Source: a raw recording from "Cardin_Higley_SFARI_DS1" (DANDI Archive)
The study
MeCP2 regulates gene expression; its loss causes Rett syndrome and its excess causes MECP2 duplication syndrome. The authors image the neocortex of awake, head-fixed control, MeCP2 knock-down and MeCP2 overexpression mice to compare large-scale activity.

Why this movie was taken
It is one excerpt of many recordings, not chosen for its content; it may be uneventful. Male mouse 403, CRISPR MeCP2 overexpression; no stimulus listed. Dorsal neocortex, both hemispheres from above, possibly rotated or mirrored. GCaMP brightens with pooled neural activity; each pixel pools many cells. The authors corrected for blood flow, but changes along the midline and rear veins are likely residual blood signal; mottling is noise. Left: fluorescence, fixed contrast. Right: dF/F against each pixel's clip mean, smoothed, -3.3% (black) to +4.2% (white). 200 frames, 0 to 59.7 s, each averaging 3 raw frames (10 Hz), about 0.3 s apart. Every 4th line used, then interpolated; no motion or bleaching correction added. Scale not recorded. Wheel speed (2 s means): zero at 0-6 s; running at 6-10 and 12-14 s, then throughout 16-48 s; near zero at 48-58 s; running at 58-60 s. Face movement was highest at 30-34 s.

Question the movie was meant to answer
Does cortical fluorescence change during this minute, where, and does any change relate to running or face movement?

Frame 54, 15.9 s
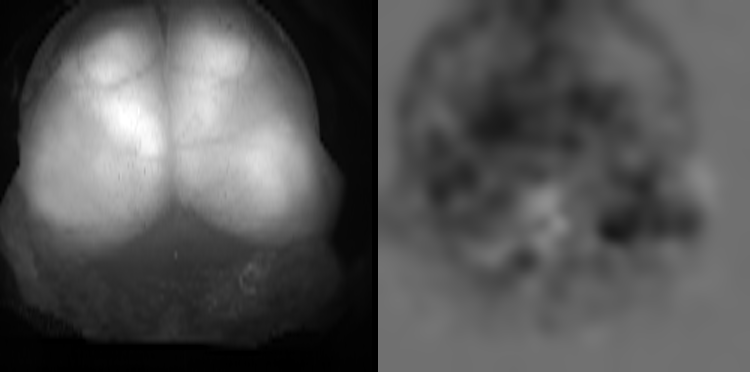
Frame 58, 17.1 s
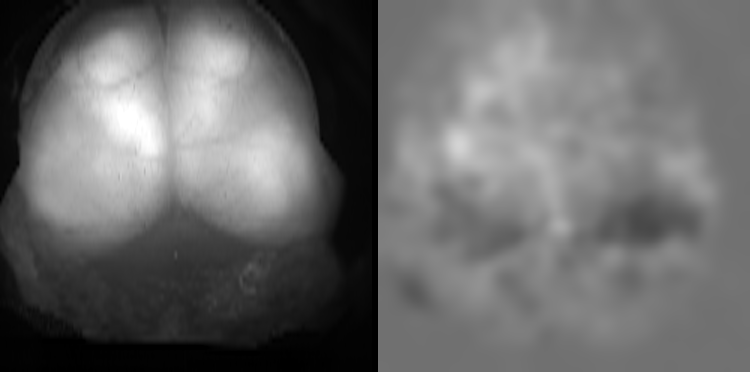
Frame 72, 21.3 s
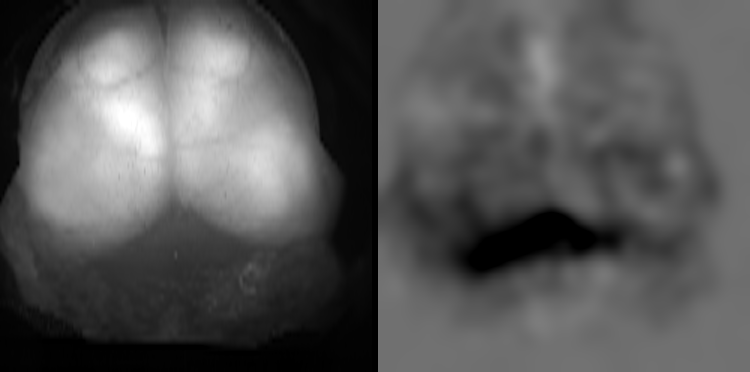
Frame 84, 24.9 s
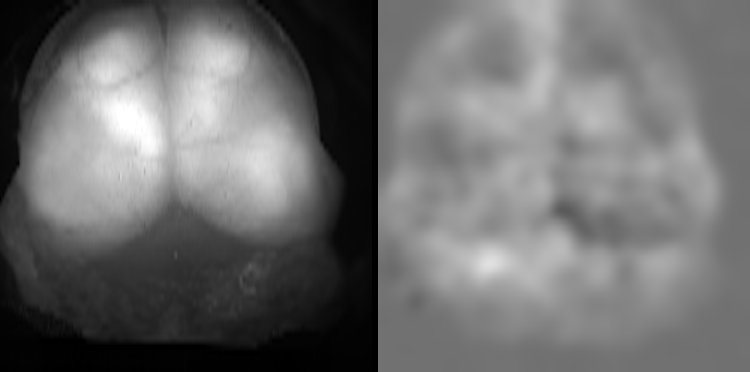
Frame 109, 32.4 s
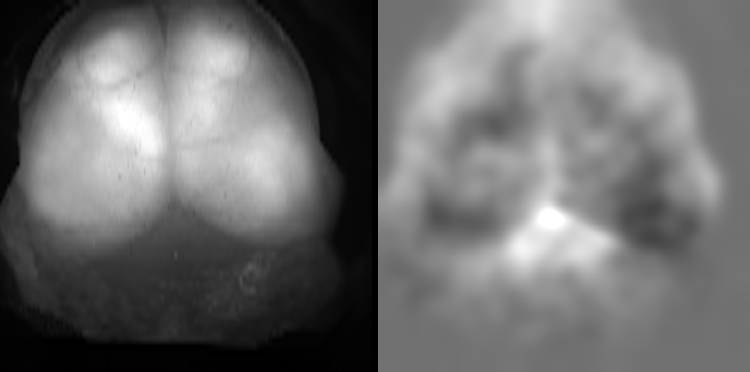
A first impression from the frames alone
A high anterolateral rim around a low centre appears twice, within the most face-active bins. Frames: at about 15.3 s, paired central patches and part of posterior cortex are low while frontal and anterolateral cortex stays high. The same layout, much stronger, appears at 32.4 s, and by 33.0 s the anterolateral patches stand apart from a deep central and posterior low. Each follows one of the largest broad surges (13.5 s and 31.5-31.8 s). From the notes, the 14-16 s bin has the second-highest face movement and 30-34 s the highest. The first episode occurs with the wheel still and the second during running, so running is not required. Known: anterolateral dorsal cortex includes orofacial motor and whisker-mouth sensory areas. Inference: orofacial drive may hold these areas up while the rest of cortex falls after a shared arousal pulse. Cautions: the sinus junction is bright at 15.3 s and 32.4 s, the rim follows the cortical edge, and a weaker frontal-central difference also appears at rest near 51 s.

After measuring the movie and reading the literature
Front-side cortex twice outlasts the rest
In one mouse, after two large brain-wide brightenings, the front and side cortex stayed bright for about a second longer than the middle and back, but neither face movement nor slowing down explains it across six clips.

Tests that failed or could not be run come first. Face movement does not predict this pattern across six clips; a deceleration trigger, which I favoured at first, is not supported (2 of 24 slowing bins vs 4 of 156 others); and a blood-signal origin cannot be excluded, because no calcium-insensitive channel or frame-resolved behaviour is available.

What is seen is narrow but sound. Twice in this minute, after broad brightenings at 13.5 s and 31.5-31.8 s, frontal and anterolateral cortex of both hemispheres stays bright while central and posterior cortex falls. At 15.3 s the front sides read about +1.5% and the centre about -0.9%; at 32.7 s about +1.8% and -0.5%. The maps match (r=0.76-0.80), the result survives 300 of 300 shifts of the measured regions, and fine image structure does not move with it. Anterolateral cortex falls 0.9-1.2 s later than the centre, a delay absent at nine other surges. It follows 2 of 14 surges, and 2 of the 3 largest.

One part must be narrowed. 'Low' is measured against a clip mean taken largely while running. Against resting periods the centre and back are near or above rest at 15.3 and 32.7 s, and clearly below only at 33.0 s. The first episode is thus persistence at the front, not suppression behind.

The face reading rests on both episodes falling in the three most face-active bins (residual Pearson 0.58, shift p 0.03). But 30-32 s, equally face-active, shows nothing, and 36-38 s shows the reverse. Control mouse 424 moves its face strongly for 14 s with the wheel still, and its contrast is mostly slightly negative. The raw contrast falls with face movement in all five other clips, though partly because anterolateral signals swing about half as far. Mouse 02 shows the sign split at its lowest face values. In favour of some movement-specific drive, another session of this mouse opens, in its most face-active bin, with paired frontal patches above a low cortex.

The best description is that regions relax at different rates after some state surges. Published work has frontal cortex staying up after spontaneous stopping (PMC10120783) and area-dependent hyperpolarization after arousal (PMC5883328). The cause here is untested, and the claim covers two events in one clip of one mouse. No paper from this dataset was found.

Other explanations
1. Orofacial drive (about 15%). For: both events fall in the top three face bins; residual Pearson 0.58 (shift p 0.03), peak-in-bin residual rho 0.52 (p 0.03), AL level vs face rho 0.66. Against: mean residual rho only 0.36 (p 0.30), and 0.14 (p 0.49) without those bins; raw contrast rho -0.30. The 30-32 s bin at face 82 has none; 36-38 s at face 63 averages -0.9 %. Control mouse 424, face 74-113 for 14 s with wheel still: rho -0.68, mostly below zero. Raw contrast is negative with face in all five others (-0.18 to -0.83). In its favour, rec_16170876 opens (0-1.2 s, top face bin) with paired, more medial frontal patches over a low cortex, map r 0.37-0.56 with the main episodes; mouse 424 has brief AL peaks at face onset (frames 150-155), frame 150 with an edge artefact.
2. Residual blood signal or uneven correction (about 25%). For: sinus +3 to +4 % at 31.2-32.4 s; dim rim; no control channel. Against: sinus only +1.5 % at frame 52, and still up at 35.4-39 s without the layout.
3. Motion, edge or display (about 5%). For: rim follows edge; whole-image gradient fit r=0.78. Against: that fit cannot separate motion from a front-back activity difference; high-passed structure correlates at most 0.25.
4. Noise: rejected; several frames, both hemispheres.

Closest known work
Nearest: PMC10120783 (opened by passages): widefield Ca2+ in 7 Thy1-GCaMP6f mice; anterior M2 activation rises further at spontaneous stopping and stays elevated after. Same: frontal cortex stays up after a transition. Differs: trial averages; no simultaneous central/posterior low in the passages read; my deceleration test does not reproduce a stopping link here. Left as new: only two single-trial examples of an anterolateral delay of about 1 s.
PMC5883328 (opened by passages): arousal gives depolarization then hyperpolarization in V1 and auditory cortex, hyperpolarization only in barrel cortex and LM. Same: area-dependent aftermath. Differs: voltage, longer filters, limb motor cortex biphasic too.
PMC8285666 (opened by passages): tongue/jaw and ALM areas act apart from whisker cortex in a licking task. Differs: trained, cue-evoked.
PMC10645427 (opened by passages): facial nerve spiking linked to PTA, RSP and M2, not described as a rim.
PMC12358812 (opened by passages): nothing matching. PMC11136495: title and abstract only.

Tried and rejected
Face as driver: p about 0.03 for two of the tests in this clip only; fails in five others. Deceleration as trigger, my own first reading: 2 of 24 vs 4 of 156 bins, not supported. Motion: whole-image r=0.78 vs at most 0.25 on fine structure. Fixed slow AL decay: lag correlations only slightly asymmetric and mixed across clips. Processing: averaging 3 frames limits timing to 0.3 s; line skipping and smoothing blur but cannot delay one region; the clip-mean baseline does create much of the apparent 'low'; damping of dim pixels shrinks the rim, so it would weaken it; upstream blood-flow correction could contribute and cannot be tested. The left panel agrees (r 0.99-1.0) but is the same corrected data.

